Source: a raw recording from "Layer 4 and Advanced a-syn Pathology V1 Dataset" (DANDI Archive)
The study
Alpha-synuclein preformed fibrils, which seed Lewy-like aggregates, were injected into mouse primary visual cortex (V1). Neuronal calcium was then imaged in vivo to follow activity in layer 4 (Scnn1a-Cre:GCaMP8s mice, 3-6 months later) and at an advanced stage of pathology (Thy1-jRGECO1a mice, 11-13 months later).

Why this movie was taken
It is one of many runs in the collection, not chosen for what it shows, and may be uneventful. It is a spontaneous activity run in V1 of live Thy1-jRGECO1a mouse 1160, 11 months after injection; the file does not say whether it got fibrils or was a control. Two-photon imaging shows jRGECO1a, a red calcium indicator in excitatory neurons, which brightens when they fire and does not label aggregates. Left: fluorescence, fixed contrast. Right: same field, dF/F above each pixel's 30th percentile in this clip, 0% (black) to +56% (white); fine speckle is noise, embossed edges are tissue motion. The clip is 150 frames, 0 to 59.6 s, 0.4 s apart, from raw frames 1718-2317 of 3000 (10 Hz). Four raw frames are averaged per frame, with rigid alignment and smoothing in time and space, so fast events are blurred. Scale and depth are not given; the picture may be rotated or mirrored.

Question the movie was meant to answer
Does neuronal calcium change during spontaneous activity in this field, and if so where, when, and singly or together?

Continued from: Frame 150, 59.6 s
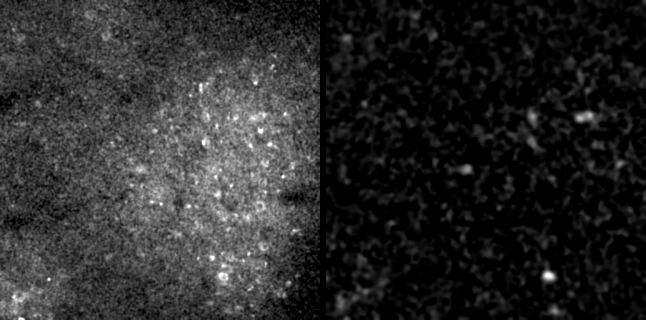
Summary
Excitatory neurons in visual cortex remain active without a task, probably driven by recurrent, thalamic and arousal-related input. Spiking admits calcium, which brightens jRGECO1a until buffers and pumps clear it, so each transient is a smeared record of firing. Here a few somata at a time rose for about half a second to several seconds and then gave way to others, and several times many rose together with the neuropil. Firing was sparse at 0 to 5 s, then shared near 6.4 s (neuropil about 8% above baseline). Turn-taking resumed by 10 s. Shared activity returned at 20.4 s (9%) and most strongly at 24.0 s (13%). A long quiet followed from 26 to 34 s, broken mainly by one central neuron firing in separate bouts. Two adjacent neurons dominated at 37 to 39 s. Neuropil rose again at 40.8 s (9%) and 43.2 s (7%), fell to near silence by 45.6 s, and rose more weakly at 46.8 and 52.8 s. Sparse firing closed the clip. Slight focus shifts dim steady puncta by about a tenth near 6 to 10, 20.4 and 24 s, but abrupt losses are no faster than jRGECO1a clears in these mice (PMC6181368).

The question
Neuronal calcium does change, and the movie answers this clearly for individual somata. They are scattered across the field, with many in its densely labelled part. The lower soma at 16.4 s, the distant upper soma at 25.2 s and the upper-central soma at 43.2 s each stand far above a quiet surround, and their rises and falls span several frames.

They fire both singly and together. Up to 17 of the 60 most responsive cells are raised at once, at 24.0 s, against at most 14 in 99% of time-shuffled data, and the number of active cells follows neuropil signal (correlation 0.70; below 0.34 in 99% of shuffles). The neuropil changes almost identically in the dense and sparse parts of the field (correlation 0.96), while puncta do not brighten with it, so it is not a change of illumination. Neuropil coherent over at least 200 µm is known in mouse V1 (PMC5519560). What drives the episodes is not shown; averaging blurs onsets, and movement may accompany arousal. Treatment is unstated, so nothing here bears on alpha-synuclein.

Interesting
1. The same neurons are recruited repeatedly. One gap-side soma is bright at 0.4, 4, 7, 22 and 42 to 43 s and more weakly at 48 and 52.8 s; a different soma nearby fires from 35 to 40 s. Such cells may belong to a preferred ensemble or be unusually excitable. Recurrence is fairly certain, its cause is not. Motion-corrected traces from all 3000 frames, compared with shuffled data, would test for ensembles, and targeted patch recording would test excitability.

2. Somatic firing sometimes separates from neuropil signal. Strong bouts ran over little neuropil signal at 27 to 30 and 37 to 38 s, whereas at 40.8 s neuropil was high with only about five of the 60 cells raised. Local and widespread drive may alternate. Confidence is moderate, because blood volume and small depth shifts can affect haze. Volumetric imaging with a calcium-insensitive marker, with pupil, whisking and running records, would test this.

3. Many small puncta stay in place from 0 to 59.6 s, and their brightness above their surroundings varies by only about a tenth. They are probably lysosomal indicator, which is known for jRGECO1a in mouse cortex (PMC4846379, PMC6181368), or neurites, and possibly signs of ageing or stress. Persistence is certain, identity is not. LAMP1 and phospho-synuclein staining, matched to these cells in treated and control mice, would help.

